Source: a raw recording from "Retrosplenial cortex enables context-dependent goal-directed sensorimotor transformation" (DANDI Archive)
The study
Thirsty head-fixed mice learn to lick for water within 1 s of a 3 ms single-whisker deflection, but only during one of two background noises, alternating every 20 trials. Licking after a 10 ms tone is always rewarded. The authors ask how context changes cortical activity flow from sensation to movement.

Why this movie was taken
It is one of many recordings collected to compare contexts, trial types, and calcium-indicator and control mice; it was not chosen for its content. Left dorsal cortex of an awake mouse is imaged through the skull. jRGECO1a (line inferred) brightens with population calcium; single cells are unresolved. One dF/F panel, -2.5% (black) to +12% (white), each pixel's 25th percentile subtracted. Anterior right, lateral up, midline along the bottom; the top right corner is outside the brain and may flicker. 200 frames, 0-29.85 s, 0.15 s each (15 raw frames averaged); 27.8 µm pixels, enlarged 2x. No haemodynamic, motion or bleaching correction was applied here. Pink noise (whisker unrewarded): whisker 2.9 s, no lick response; no-stimulus trial 12.2 s, no lick response; tone 22.6 s, first lick ~23.0 s, water. Other movements are unlisted. Approximate atlas positions (x,y %): whisker S1 36,42; whisker S2 34,26; auditory 26,18; tongue/jaw S1 61,41; tongue/jaw M1 74,52; anterolateral motor 80,66; whisker M1/M2 70,81; retrosplenial 43,90.

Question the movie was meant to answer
Does cortical fluorescence change around each trial event or at other times, and if so where and when?

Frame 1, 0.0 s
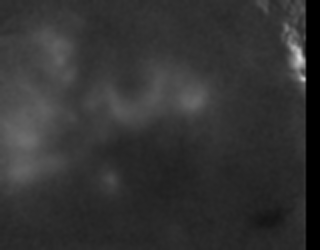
The system is the left dorsal cortex of an awake, thirsty mouse, a sheet of interconnected sensory and motor areas. Layered excitatory and inhibitory neurons in each area receive thalamic input and exchange signals over long-range axons. Spiking and synaptic input raise calcium, and jRGECO1a reports the pooled rise from many somata and neuropil. A whisker deflection normally reaches whisker S1 through brainstem and thalamus, then S2 and whisker motor cortex. Licking engages tongue/jaw sensory and motor areas, and a tone drives auditory cortex. The experiment asks whether context gates this flow: under pink noise the whisker cue is worth nothing, while the tone still earns water.

No listed stimulus has arrived, yet the cortex is already unevenly active. Modest signal occupies the posterior cortex, probably visual areas, with a separate posterolateral patch behind the auditory position. A focus sits at tongue/jaw S1, and a curved band borders whisker S1, while frontal motor and most medial cortex stay near baseline. A small spot lies between whisker S1 and retrosplenial cortex, perhaps in parietal or trunk cortex. This probably reflects spontaneous activity or unlisted face movements, though uncorrected blood-volume changes could contribute. One frame cannot separate these, but it shows that any evoked response must be judged against a structured, ongoing background.

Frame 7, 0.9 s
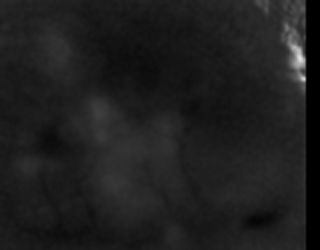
The cortex is running spontaneous, patchy activity, with no listed stimulus driving it. Populations in lateral somatosensory cortex, just anterolateral to the whisker S1 position, surge by 0.3 s and briefly join tongue/jaw S1, then fall most of the way back within one 0.15 s step. A smaller focus between these areas flares at 0.6 s and is gone by 0.8 s. Such steps are too quick for blood-volume change alone, so calcium probably dominates these bursts, perhaps driven by unlisted whisker or face movement, or by recurrent thalamocortical input.

Posterior, probably visual, cortex behaves differently: its signal holds until about 0.5 s, then drains away over the next few frames. By 0.9 s lateral S1 is quiet, and weak signal remains at the posterior edge of whisker S1 and over cortex medial to it, probably limb/trunk S1 and parietal areas. This looks like activity shifting medially, but a traveling wave is not established. The broader dimming may include a haemodynamic component.

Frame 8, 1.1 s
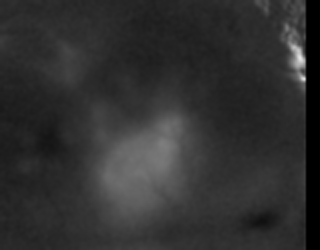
Limb and trunk somatosensory cortex, probably with adjoining parietal cortex, now activates as a block. The territory medial and anterior to whisker S1 was only faintly active at 0.9 s, but within one 0.15 s step it rises to roughly 4% dF/F. It is strongest at its anterolateral end, probably near forelimb S1. Most of the cortex rises by about 1% in the same step, including tongue/jaw S1, and whisker S1's posterior edge gains even less, so the strong recruitment is regional.

A rise this fast points to calcium in many neurons firing together rather than to blood volume. Paw or postural movement could drive it through thalamus, with recurrent excitation spreading it across neighbouring body maps; a spontaneous burst is equally possible because no movement record is given. The medial shift noted earlier is now much clearer, but the whole block brightens within one step, so no moving front is resolved. The whisker stimulus is still nearly 2 s away, so this is not an evoked response to it.

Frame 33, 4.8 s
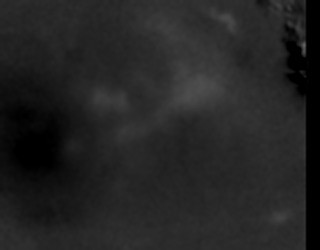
The somatosensory cortex keeps shifting among local active populations, and no response can be assigned confidently to the 2.9 s whisker deflection. The limb/trunk block is back near baseline by 1.7 s, when activity instead occupies lateral S1 between the whisker and tongue/jaw positions. That population stays active, joined by tongue/jaw S1 at 2.4 s and by a band posterior to whisker S1, and shrinks to a compact focus by 2.7–2.9 s. At 3.0 s the focus brightens to about 3% for one 0.15 s step while whisker S2 rises slightly, then both drop. The deflection may have boosted it, but the site was already firing, lies off the approximate whisker S1 position, and whisker S1 itself barely changes. By 3.6 s tongue/jaw S1 has brightened; motor areas show no clear focal recruitment, consistent with no lick response.

The largest change is posterior: probable visual cortex drops between 3.0 and 3.6 s to the floor of the scale, stays there for about 1 s and has only partly recovered by 4.8 s. Its neurons may have fallen silent together, but increased blood volume absorbing light could also explain this sustained dip. Its timing after the whisker cue does not establish causation in one trial.

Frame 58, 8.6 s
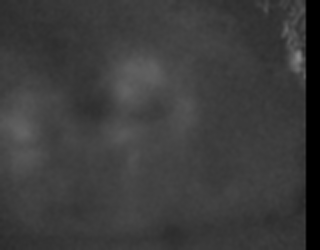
Lateral S1 alternates between bursts and quiet, then a much stronger burst appears medial to whisker S1 and visual cortex surges behind it, though no listed stimulus falls in this interval. Populations anterolateral to whisker S1 join tongue/jaw S1 at 5.4 s, fall below their surroundings by 6.0 s and surge again at 7.4 s. That dip could be synaptic suppression after a burst, a local blood-volume rise, or both. Posterior, probably visual, cortex recovers from its earlier low by 6.0 s but dips again briefly near 6.9 and 7.7 s.

A compact focus at the medial border of whisker S1, perhaps trunk S1 or parietal cortex, lights by 7.7 s, reaches roughly 9% dF/F at 8.0 s and by 8.6 s has almost gone. Visual cortex jumps within one or two steps to 4–5% at 8.1 s, then fades. Their speed and confinement favour synchronous calcium activity. Most of the cortex also brightens by 1–2%. Self-initiated movement, with its sensory feedback and arousal, could explain the sequence: fine anterior features and the outer edge change abruptly by 8.0 s, suggesting a small displacement, which could also contribute to the broad rise.

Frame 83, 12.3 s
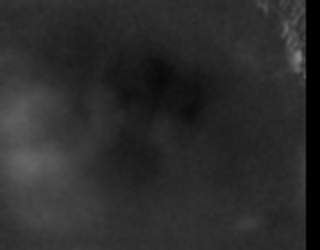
Lateral somatosensory cortex fires two rounds of bursts, then falls silent or darkens while posterior, probably visual, cortex stays active. At 9.2 s a focus sits on the approximate whisker S1 position beside a second one at tongue/jaw S1. Whisker S1 fades by 9.8 s, and tongue/jaw S1 flares alone near 10.1 s. The strongest burst follows at 10.8–11.0 s, when lateral S1 anterolateral to whisker S1 reaches about 5% dF/F with tongue/jaw S1 near 3%; most of it is gone one 0.15 s step later. Unlisted whisking or jaw movement could drive such pairing. Posterior cortex drops at 9.8 s, climbs during this burst to a peak near 5% at 11.1 s, and stays raised over a wider area at 12.3 s, with a small dark spot between it and whisker S1 at 10.8–11.0 s.

A dark patch opens between whisker and tongue/jaw S1 by 11.6 s while a band medial to whisker S1 lights up; by 12.2 s the patch nears the scale floor and includes tongue/jaw S1. Less spiking after the bursts, delayed blood-volume increase, or both could explain it. The dip began before the 12.2 s no-stimulus trial, in which nothing was delivered, so it reflects ongoing dynamics and again cautions against reading single-trial changes as evoked.

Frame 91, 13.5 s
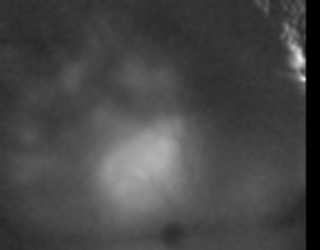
Limb and trunk somatosensory cortex, probably with adjoining parietal cortex, erupts into a large synchronous burst 1.3 s into a trial in which nothing was delivered. The population is barely raised at 13.1 s, rises first toward its posteromedial, probably hindlimb/trunk, end at 13.3 s, then reaches about 7% dF/F across the block at 13.5 s, brightest toward the forelimb side. That order hints at anterolateral spread, but two time points cannot establish a wave. The territory resembles the 1.1 s block, suggesting a recurring functional unit.

Self-initiated limb or postural movement, with returning sensory input and arousal, is a plausible cause. Medial frontal cortex and most other areas rise weakly too, although simultaneous changes at the midline and outer edge suggest displacement that may contribute.

Beforehand, a focus near whisker S1 flares briefly at 12.4 s, visual cortex fades, and a patch just behind the auditory position lights by 13.1 s without a tone. The dark tongue/jaw patch persists until 13.1 s, then partly lifts during the broad rise.

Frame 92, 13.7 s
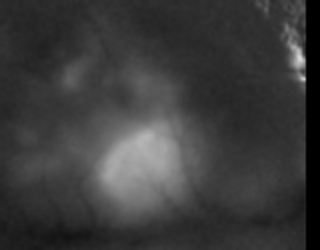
The limb/trunk population holds its burst for another 0.15 s while the rest of the cortex falls back, so the strong activity is now more clearly regional. The block stays near 7% dF/F. Its brightest part is now the posterolateral border facing whisker S1, and the forelimb-side focus has softened, so the anterolateral spread hinted at earlier does not continue. Sustained firing, probably from continuing limb or postural feedback and local recurrence, could hold the plateau, although jRGECO1a's slow decay would also prolong a brief burst.

Medial frontal and retrosplenial cortex dim by about 1.5% in this step. Fine dark, vessel-like lines appear across the block and medial cortex at the same time, and the midline features change, so tissue displacement probably explains much of the broad rise and fall and may sharpen the block's edge. A small patch posterolateral to whisker S1 has emerged with the block. It lies medial to the flare seen behind the auditory position at 13.1 s, so it is a different population, perhaps posterior S2 or association cortex receiving the same limb input. A weak band remains in lateral S1.

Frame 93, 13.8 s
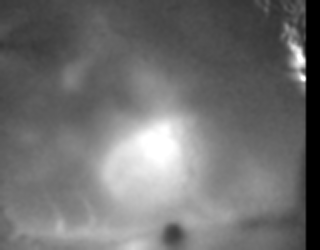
Neurons at the anterolateral end of the limb/trunk block, probably forelimb S1, fire a second, stronger burst. Their signal climbs from about 7% to at least the 12% ceiling in one 0.15 s step, so the true peak is hidden. The rest of the block rises about 3–4% and most of the cortex about 3%, so this focus is the clearest added activity outside the midline. The 13.7 s softening there was therefore a brief lull, and renewed recruitment fits better than a steadily moving wave.

A new paw movement or postural adjustment, with sensory feedback amplified by local recurrence, probably drives it, though no movement record confirms this. Medial frontal cortex, including the approximate whisker M1/M2 position, also rises about 5%, perhaps reflecting motor engagement or arousal. Retrosplenial cortex along the midline gains about 6%, as much as the forelimb focus. Vessel-like lines and a dark spot there change abruptly, so displacement probably accounts for part of this medial rise and could exaggerate the peak. Tongue/jaw motor cortex shows no distinct focus, consistent with no licking.

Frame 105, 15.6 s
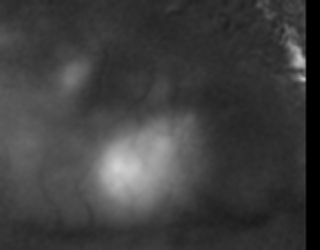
The mouse is probably making a prolonged bout of body movement, with limb/trunk S1 repeatedly re-driven rather than decaying from one burst. The forelimb end holds the 12% ceiling to 14.3 s, most of the block nears it at 14.6–14.7 s, and after a drop by 15.0 s it surges again at 15.3 s while frontal cortex gains less than 1%. That regional rebound requires fresh input, consistent with renewed sensory feedback. By 15.6 s activity is strongest at the posterior, probably hindlimb/trunk, end and the forelimb side has faded more.

Lateral S1 between the whisker and tongue/jaw positions joins from 14.1 to 14.7 s at about 9–11%, perhaps through face movement. Frontal motor cortex rises broadly to about 7–8%, then falls to 2% by 15.0 s without a distinct tongue/jaw focus. This could reflect arousal or motor engagement, but altered midline vessel contrast, largely reset by 15.6 s, suggests displacement contributes. Posterior, probably visual, cortex brightens to 7–8% at 15.3 s and falls by more than half by 15.6 s. The patch posterolateral to whisker S1 brightens and dims with the limb block, which suggests a second area sharing its drive.

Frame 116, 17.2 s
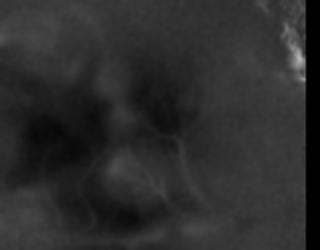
The prolonged limb/trunk S1 activation finally ends, and parts of the cortex fall into a dark, probably quieter state. Forelimb-side neurons fire once more at 15.9 s, joining the hindlimb/trunk end, and a weak broad rise at 16.4 s briefly lifts the block again. It then shrinks toward its posterior, hindlimb/trunk, edge by 16.6 s and is only a remnant of about 2% by 17.2 s. Loss of sensory drive as the presumed movement stops, plus jRGECO1a decay, would explain this.

Whisker and lateral S1 rise to 2–2.5% at 16.4–16.6 s, while the patch posterolateral to whisker S1 fades with the block. Probable visual cortex then drops near the scale floor along its posterior edge at 17.0–17.1 s; by 17.2 s that edge has partly recovered and the dark zone lies closer to whisker S1. So quick a relocation favours shifting neuronal silence over blood volume alone. A dark patch opens between forelimb and tongue/jaw S1 at about 16.7 s, as the block there collapses, and spreads, so delayed blood-volume increase is plausible there; the newly bright vessel-like lines show that vascular change or displacement contributes.

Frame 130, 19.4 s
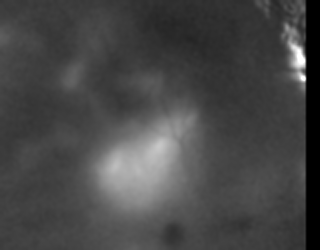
The cortex passes through a brief, moving lull, then the limb/trunk S1 block erupts again, over 3 s before the tone. Probable visual cortex falls below the scale floor at 17.6–17.9 s and largely recovers by 18.0 s, when the deepest dip lies over whisker and lateral S1. Recovery that fast argues against blood volume alone and fits a transient pause in local firing. Its clipped edge hides its true depth.

The lull is interrupted at 18.2 s, when lateral S1 and tongue/jaw S1 flare together for one 0.15 s step and fall dark again. From 18.6 to 18.9 s two foci grow, one near whisker S1 and one just medial to tongue/jaw S1, perhaps from face or paw movement. The limb/trunk block is near baseline at 18.6 s, reaches about 6% at 19.1 s and 8–9% at 19.4 s, with hindlimb/trunk and forelimb-side peaks and an arm toward tongue/jaw S1. This resembles the 13.5 s burst, supporting a recurring unit recruited by self-initiated limb movement. The patch posterolateral to whisker S1 returns with it, as in the earlier bout. Frontal cortex barely rises, so any broad displacement effect, suggested by vessel and midline contrast changes, is a small part of this burst.

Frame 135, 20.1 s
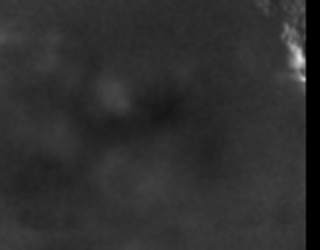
The limb/trunk S1 burst shuts off without being re-driven. Its signal falls at every step, from 8–9% dF/F at 19.4 s to about 1% by 20.1 s, unlike the 13.5–15.9 s bout with its repeated surges. The forelimb and hindlimb/trunk peaks melt into one even patch, and the arm toward tongue/jaw S1 is gone by 20.0 s. Halving every few tenths of a second is close to jRGECO1a's own decay, so most firing probably stopped near 19.4–19.5 s, perhaps as a brief limb movement ended. The midline dark spot fades over the same period, consistent with tissue settling after movement.

Lateral S1 follows its own course. A weak focus anterolateral to whisker S1 strengthens by 19.6 s, spreads, and by 20.1 s gives way to a compact focus near the whisker S1 position. Cortex between that focus and tongue/jaw S1 darkens to about −1%, from reduced firing, delayed blood-volume increase, or both. With the tone still 2.5 s away, this is spontaneous activity, perhaps whisking.

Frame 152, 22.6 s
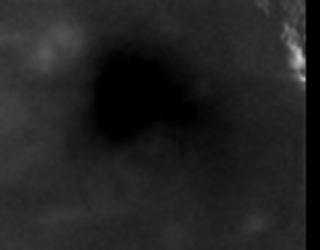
Somatosensory cortex falls into its deepest and widest trough yet just as the tone is due. Lateral S1 fires a band from whisker S1's medial border toward tongue/jaw S1 at 21.0 s, then gives way to darkness between them by 21.8 s, when retrosplenial cortex also dips. At 22.1–22.2 s visual cortex surges to about 4%, with foci at whisker S1's posteromedial edge and tongue/jaw S1, while a dark core already sits over whisker and lateral S1. By 22.6 s the bright areas have faded and the trough, below the −2.5% floor, covers whisker S1 and reaches tongue/jaw S1. Such rapid reshaping suggests synchronous neuronal silence, as in quiet-wakefulness slow fluctuations elsewhere, perhaps deepened by blood volume. It began before the tone, so the tone did not start it.

Two small patches behind the auditory position first appear at 22.5–22.6 s, as the tone sounds, and could be an early response, but brief flares occurred nearby at 13.1 and 16.7 s without sound. A small medial frontal focus persists from 21.8 s. The broad 20.6–21.3 s rise accompanies vessel and midline changes, so displacement probably contributes.

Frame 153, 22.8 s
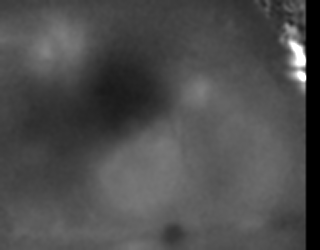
The mouse is moving from hearing the tone toward licking: cortex switches from a deep trough to broad activation within one 0.15 s step, about 0.2 s before the first lick. Limb/trunk S1 climbs from near zero to about 4% dF/F, a compact focus lights next to tongue/jaw S1, and a frontal band spanning motor cortex rises to about 3%. Early jaw opening and postural preparation probably send sensory feedback to the body maps while motor areas engage. Tongue/jaw M1 shows no separate peak.

The two patches behind the auditory position also strengthen, from about 2% to 4–5%, while cortex just medial and posterior to them stays near 1%. They started as the tone sounded and stand out more than any earlier soundless flare there. In another recording of this mouse a tone lit a patch close by at the same delay, so an auditory response is probable, though one trial cannot prove it. Whisker S1 rises but stays lowest, near −1%, so activation is not uniform. The midline dark spot returns, so displacement probably inflates the broad rise; the regional differences and speed still favour calcium.

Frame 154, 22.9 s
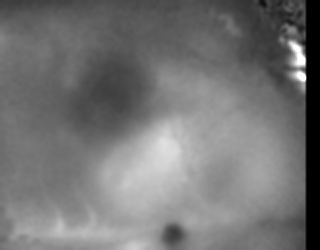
Sensorimotor cortex is now strongly engaged as licking begins, with this frame falling at about the first lick (~23.0 s). The limb/trunk S1 block roughly doubles, from 4% to about 8% dF/F in one step, and its anterolateral, probably forelimb, end reaches about 10%. Frontal motor cortex climbs to about 6–7%, while the tongue/jaw S1 focus merges into a broad band extending toward tongue/jaw M1, which still lacks a separate peak. Motor commands for tongue and jaw, forelimb or postural adjustment and their sensory feedback probably combine with arousal.

The patches at and behind the auditory position lose their distinctness, staying near 4% or dipping slightly as their surroundings rise. That fits a brief tone response ending, but does not prove one. Whisker S1 rises to about 1–2% yet remains lowest, so its trough is filling late. New streaks along the midline and outer edge indicate displacement, which probably inflates the broad rise but poorly explains the forelimb focus.

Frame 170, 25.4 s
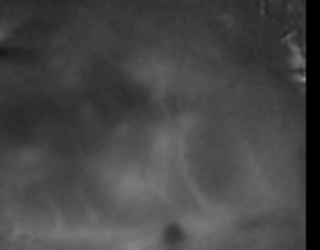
The mouse is probably drinking its reward: after the first lick, activity narrows from a broad sensorimotor surge to a persistent focus in lateral S1 and pulses in the limb maps. The lateral focus separates by 23.1–23.4 s anterolateral to whisker S1, still short of the tongue/jaw position, reaches about 8–9% dF/F at 24.0–24.5 s, dips at 24.8 s, peaks again near 8% at 25.1 s and collapses to under 3% by 25.4 s. It probably represents lips, snout or mouth, re-driven by repeated contact during licking; jRGECO1a decay alone could not produce the second peak.

The limb/trunk block pulses separately. It falls by 23.4 s, reaches about 11% at 23.7 s along its forelimb end and whisker-facing border, then collapses by 24.1 s. At 24.6 s a smaller forelimb-side patch points toward tongue/jaw S1, where a small tip glows. The hindlimb/trunk end then fires in turn, from about 4% to 7% at 25.2 s. These pulses suggest successive limb or postural movements. Frontal cortex partly rebounds at 23.7 s, then declines to 2–3%, without a tongue/jaw M1 focus. Whisker S1 climbs slowly to about 3% at 24.0 s before sinking again, and posterior cortex dims; delayed blood volume may deepen this, as vessel-like lines emerge.

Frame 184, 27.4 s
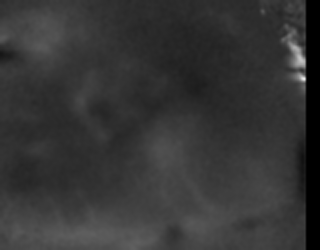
Cortex settles from the reward-period surge into quieter, patchy activity resembling the pre-tone background. The limb/trunk S1 remnant, about 4% dF/F at 25.4 s, is gone by 26.1 s, and its forelimb side dips to roughly −1% by 26.7 s. Frontal motor cortex fades toward baseline and the area around tongue/jaw S1 darkens by 27.2 s, fitting a pause in licking, though lick times after the first are not given. Reduced firing and delayed blood-volume increase could both contribute.

Lateral S1 still recruits local populations. Foci at whisker S1 and anterolateral to it appear at 26.1 s, give way to a single 3–4% focus between them by 26.4 s, then shift toward whisker S1 and fade by 27.4 s, leaving a faint arc along its posterior border. Unlisted whisking or snout movement could cause this. The patch behind the auditory position flares at 25.6 and 27.2 s without a tone, further weakening its value as a tone response. Forelimb-side S1 weakly reactivates at 27.4 s, to about 2%.

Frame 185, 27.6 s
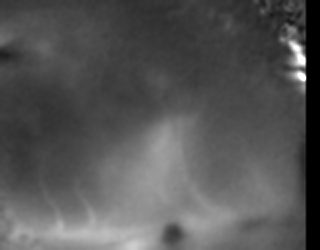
Limb/trunk S1 erupts again about 5 s after the tone, with no listed stimulus or lick to explain it. The weak forelimb-side activity of 27.4 s (about 2% dF/F) proves to be the leading edge: within one 0.15 s step the block fills to about 5–6%, strongest in a wedge at its anterolateral, probably forelimb, end and extending back toward hindlimb/trunk. A renewed paw or postural movement, with feedback through thalamus and local recurrence, probably recruits this unit as in the earlier bursts.

Lateral S1 is largely left out. Whisker S1 stays near 1%, its posterior arc is lost, and the patch behind the auditory position becomes less distinct. Frontal cortex rises more modestly, without a tongue/jaw M1 focus, so there is no clear sign of licking.

Medial and retrosplenial cortex also reach about 6–8%, but bright vessel-like lines and a sharper midline dark spot appear there simultaneously, so displacement probably accounts for much of that medial rise and may sharpen the block's anterior edge.

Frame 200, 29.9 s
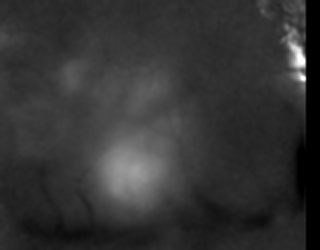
The long burst in limb/trunk S1 narrows onto its posteromedial, probably hindlimb/trunk, end while the rest of the cortex quietens. The broad rise first peaks at 27.8 s, with frontal cortex near 5% and retrosplenial cortex near 8% dF/F, and lateral S1 anterolateral to whisker S1 flares to about 7% at 27.9 s and has faded by 28.4 s, perhaps from brief snout or face movement. The whole block then strengthens to about 10%. By 28.8 s the forelimb wedge is weaker than the hindlimb/trunk population, which reaches the 12% ceiling, dips to about 10% at 29.3 s and peaks again at 29.4 s. Holding that level needs continuing input, plausibly hindlimb or trunk feedback with local recurrence. Its halving to about 6% by 29.9 s fits firing slowing or stopping, followed by jRGECO1a decay.

Frontal cortex sinks to near zero by 29.4 s, so no licking signature accompanies the focus. Midline vessel contrast reverses from bright to dark while the focus stays strong, so displacement, or delayed blood-volume change, cannot explain it. The patch posterolateral to whisker S1 brightens with the block from 28.2 s and fades with it, as in the earlier bouts, so it tracks limb activity rather than sound.

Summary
Each area of dorsal cortex combines thalamic input with signals from other areas, and jRGECO1a reports the pooled calcium of its neurons. In this awake mouse the system never rested. Local populations in lateral S1 flared and quietened throughout, and posterior, probably visual, cortex fell (3.6–4.8, 17.6 s) and surged (8.1, 11.1, 15.3 s). A limb/trunk S1 block, probably with parietal cortex, erupted repeatedly: at 1.1 s, from 13.5 to about 16 s, at 19.1–19.4 s, around and after the first lick, and from 27.6 s to the end. These bursts probably reflect self-initiated movement with returning sensory feedback, though no movement record confirms it. Between them, parts of cortex sank into dark troughs (12.2, 17.2, 22.6 s) through reduced firing, blood-volume increase or both. After the tone, limb/trunk S1, frontal motor cortex and a focus beside tongue/jaw S1 rose together (22.8–22.9 s). A lateral S1 focus then persisted to 25.2 s, probably driven by mouth contact during drinking. By 29.9 s only the fading hindlimb/trunk focus remained strong.

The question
Partly. Fluorescence clearly changes around the rewarded tone: between 22.6 and 22.9 s limb/trunk S1, tongue/jaw S1 surroundings and frontal cortex rise just before or at the first lick, with lateral S1 active until 25.2 s. Displacement probably inflates the broad component, most near the midline; a calcium-insensitive control mouse changed by only about 2% broadly and 4% at the midline. Patches behind the auditory position appear as the tone sounds and peak at 22.8 s, a probable tone response, though weaker soundless flares occur there. Lateral S1 brightens for one step at 3.0 s, but it was already active, so no response can be assigned to the whisker deflection. The no-stimulus trial is followed by one of the largest bursts (13.5–15.9 s), and others occur at 8.0, 19.4 and 27.6–29.4 s. One trial of each type, in one context, cannot show gating.

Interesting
1. Limb/trunk S1 recurs as a unit whose two ends separate: the forelimb side dominates at 13.8 and 23.7 s, the hindlimb/trunk end at 25.2 and 28.8–29.9 s. This could reflect different movements sharing local recurrence. Recurrence is highly certain, the cause moderately so. Align bursts to limb video, then silence thalamic input.

2. Whisker S1 enters a deep trough by 22.6 s and stays lowest while its neighbours activate at 22.8–22.9 s. Synchronous silence, movement-related suppression or blood volume could cause it. The trough is certain, its neuronal origin moderately likely. Use haemodynamic correction, indicator-free control mice and electrophysiology, and ask whether troughs predict whisker detection.

3. A small patch posterolateral to whisker S1 follows the limb/trunk block closely (correlation about 0.9 here and 0.85 in another recording of this mouse) at 13.5–16.5, 19.1–19.5 and 28.2–29.7 s. It is separate from the patches behind the auditory position that flare at 13.1, 22.8, 25.6 and 27.2 s. It may be a second limb area in posterior S2 or association cortex. The coupling is highly certain, the identity is not. Map it with limb touch and sounds, then silence limb S1.

